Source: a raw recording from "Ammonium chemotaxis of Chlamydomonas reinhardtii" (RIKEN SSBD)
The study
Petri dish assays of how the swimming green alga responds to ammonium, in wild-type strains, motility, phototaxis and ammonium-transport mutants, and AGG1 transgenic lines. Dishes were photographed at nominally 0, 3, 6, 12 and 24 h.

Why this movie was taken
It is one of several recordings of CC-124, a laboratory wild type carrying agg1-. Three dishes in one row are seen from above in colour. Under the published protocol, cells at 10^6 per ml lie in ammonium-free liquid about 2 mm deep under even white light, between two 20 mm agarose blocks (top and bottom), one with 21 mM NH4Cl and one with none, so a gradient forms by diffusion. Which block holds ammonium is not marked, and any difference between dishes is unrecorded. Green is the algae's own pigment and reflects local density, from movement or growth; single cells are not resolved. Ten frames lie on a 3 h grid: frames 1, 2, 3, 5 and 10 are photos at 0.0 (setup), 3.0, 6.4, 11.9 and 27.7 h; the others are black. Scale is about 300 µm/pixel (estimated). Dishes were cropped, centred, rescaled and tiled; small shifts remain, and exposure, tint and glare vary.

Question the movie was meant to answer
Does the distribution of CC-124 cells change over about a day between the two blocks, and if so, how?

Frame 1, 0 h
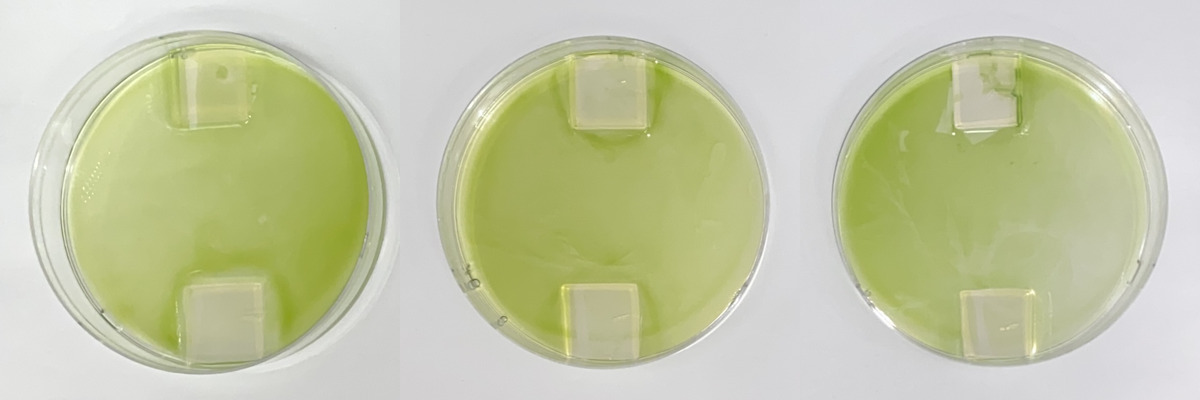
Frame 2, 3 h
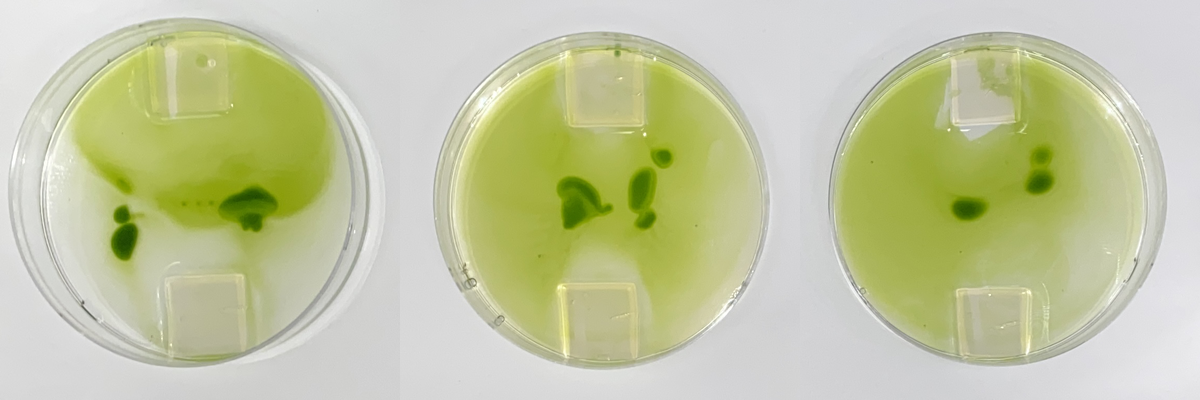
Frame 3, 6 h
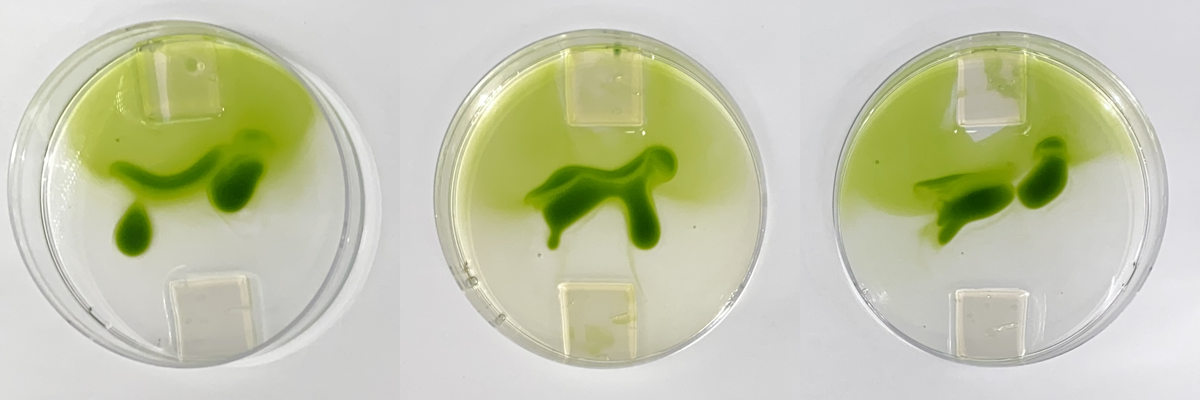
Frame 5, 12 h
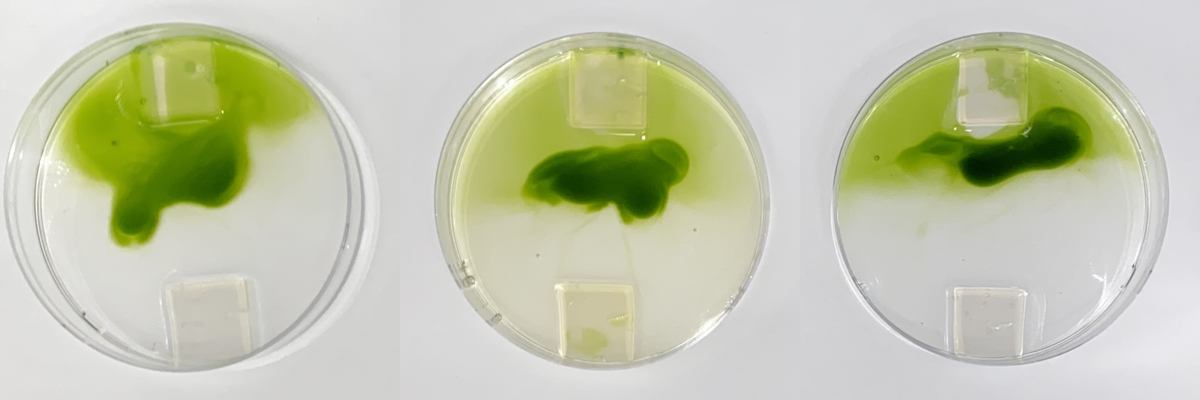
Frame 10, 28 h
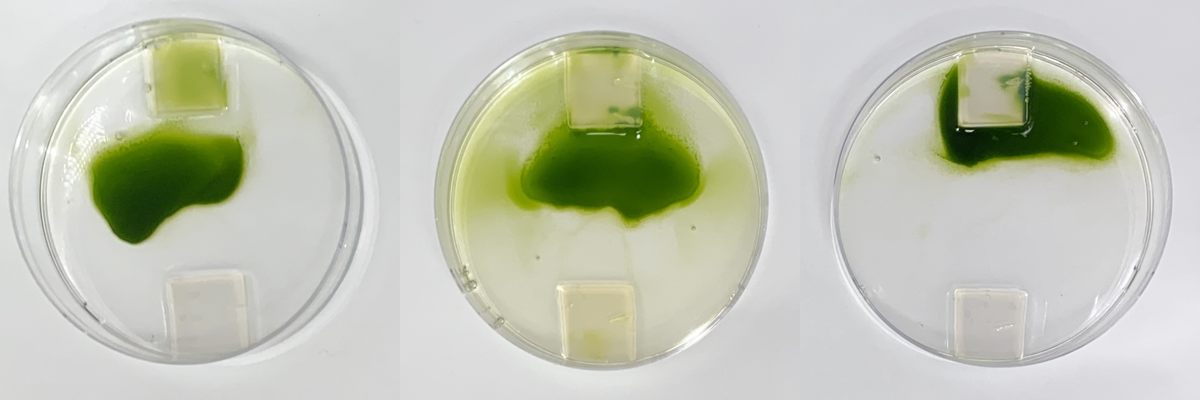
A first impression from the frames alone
Cells near the upper block disappear from the liquid while the crowd stays farther from that block. Seen: at 12 h a green suspension surrounds the first dish's upper block and merges with the mass. At 28 h that liquid is clear up to the rim, while the compact, darker mass lies below the block with a clear gap. Inference: if those cells joined the mass, many swam away from the block they had been near. Simple attraction to that block does not predict this. Candidates are attraction to the crowd (shade-seeking by negatively phototactic cells), avoidance of the highest ammonium level, a gradient that has flattened or been depleted, or settling under the block. The third dish's far rim also cleared, but its mass reached the block, so only the first dish separates crowd from block.

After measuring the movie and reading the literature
Scattered algae vanish as a stalled crowd darkens
In one dish of nine, scattered algae vanished from the open liquid around a block between 12 and 28 hours while a dense crowd about 7 mm away darkened; they may have joined that crowd, which was not directly seen, and algae lying directly under the block stayed.

What is missing comes first. Whether the vanished cells swam into the crowd cannot be tested: the change lies between two photos 16 h apart, and no time-lapse, labelled cells, altered light or ammonium measurement exists for this dish.

Chlamydomonas CC-124 cells in this assay are reported to gather near the centre and then move as a group to the ammonium source by 24 h. In one dish of nine over three movies, something else is seen. At 12 h a green suspension surrounds the upper block and the crowd's fringe touches it. At 28 h the open liquid there is as clear as medium (right flank blue absorbance 2.59 to 0.01), with 94% of the pigment beside and above the block gone, and the crowd lies about 7 mm away at one threshold. Its dense core did not clearly retreat: at a stricter threshold the top edge stays put (31 to 32 px), and just below the block it came slightly nearer. The crowd lost its fringe, darkened, and spread down and left.

Under the block the green stayed the same (blue 0.95 to 0.94; little change with any of four references). So only open liquid lost cells. This counts against cells hiding there, and weakly against repulsion by high ammonium, although those cells may be trapped and the source block is unmarked.

The likeliest account is that stragglers joined a stalled crowd. Green bridges to distant crowds precede similar clearing at the upper blocks in 2 of 6 dishes of the other movies, both in one movie. Dishes without blocks, probably under one-sided light, also empty: 4 of 6 almost fully, the two yellow ones down to a residual tint. Against this, growth alone could supply the crowd's gain (doubling 14.3 h), yet total pigment rose only 1.04-fold, so the balance proves nothing. Death or settling between photos, drift and a light bias remain possible.

The cue is untested. Shade has been argued for Euglena, but phototaxis mutants still chemotax, which speaks against it here.

Imaging cannot explain the clearing: each photo was referred to its own clear liquid, and block spacing is constant to about 2 px (edges). Cropping and rescaling shift positions by a few pixels, glare spoils the left flank, and dark pixels saturate, so gap size and crowd total are approximate. A view from above sums depth and cannot separate swimming from settled cells in the crowd.

The nearest paper opened is the source paper, PMC10319813. What remains new is one dish with a stalled crowd, cleared liquid and retained cells: a modest variant of known behaviour.

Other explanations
(1) Flank cells went under the agarose: about 8%; the amount there is unchanged, though exchange or a few entries cannot be excluded. (2) Death, bleaching or settling in place: about 7%; flanks return to clear-liquid absorbance with no visible film, but no photo exists between 12 and 28 h; crowd gain could then be growth. (3) Avoidance of the highest ammonium: about 7%; cells persist under the upper block, and dish 3's crowd surrounds its upper block, but the source block is unmarked and the cells under it may be trapped. (4) Whole-dish light bias or liquid drift carrying cells: about 18%; paper says any light gradient strongly biases cells, and the crowd moved about 8 mm sideways; dishes 2 and 3 ended elsewhere, but with no light record. (5) Flattened or consumed gradient: compatible with the main account as a reason for the stall; the paper reports a gradient up to 24 h, the photo is at 27.7 h. (6) Imaging: see full report; cannot make the clearing, can affect the gap's size.

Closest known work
Nearest: PMC10319813 (opened; source paper): same strain and assay, central gathering then group migration. Differs: its crowd reaches the source by 24 h; left as new is one dish whose crowd stalled while open liquid nearer the block cleared, with cells kept under the block. PMC5199022 (opened, passages): Euglena move to darker regions above a critical light level and shade under dense patches is argued to make uniform density unstable; other species, light from below, no ammonium. PMC10063821 (opened, passages): Euglena under uniform bottom light gather into localised patches with few cells elsewhere; other species and convection. PMC5471259 (opened, passages): Chlamydomonas accumulate at a local light and then spontaneously leave it; light on short times, not ammonium. PMC11621555 (opened by search terms only): later chemotaxis work using lanes; no crowd passage found. PMC3378596, PMC4823988, PMC8309459: abstracts only.

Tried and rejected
My first draft said the crowd core moved back about 4 mm: withdrawn, because the top edge at R>1.0 is unchanged (31 to 32 px) and just below the block the core edge moved slightly nearer (44 to 37 px). Pigment balance as proof of transfer: rejected because of growth, saturation and a mask that includes fringe. Whole-block pigment sum: replaced by a stripe-free area with four references, which shows no change. Phase correlation of the lower half disagreed with landmarks for some frames, so hand-read block edges were used. Claim that only dish 1 separates crowd from block: true in this movie, not across the dataset. Left flank reads below zero at 28 h from glare; the right flank is the cleaner test.

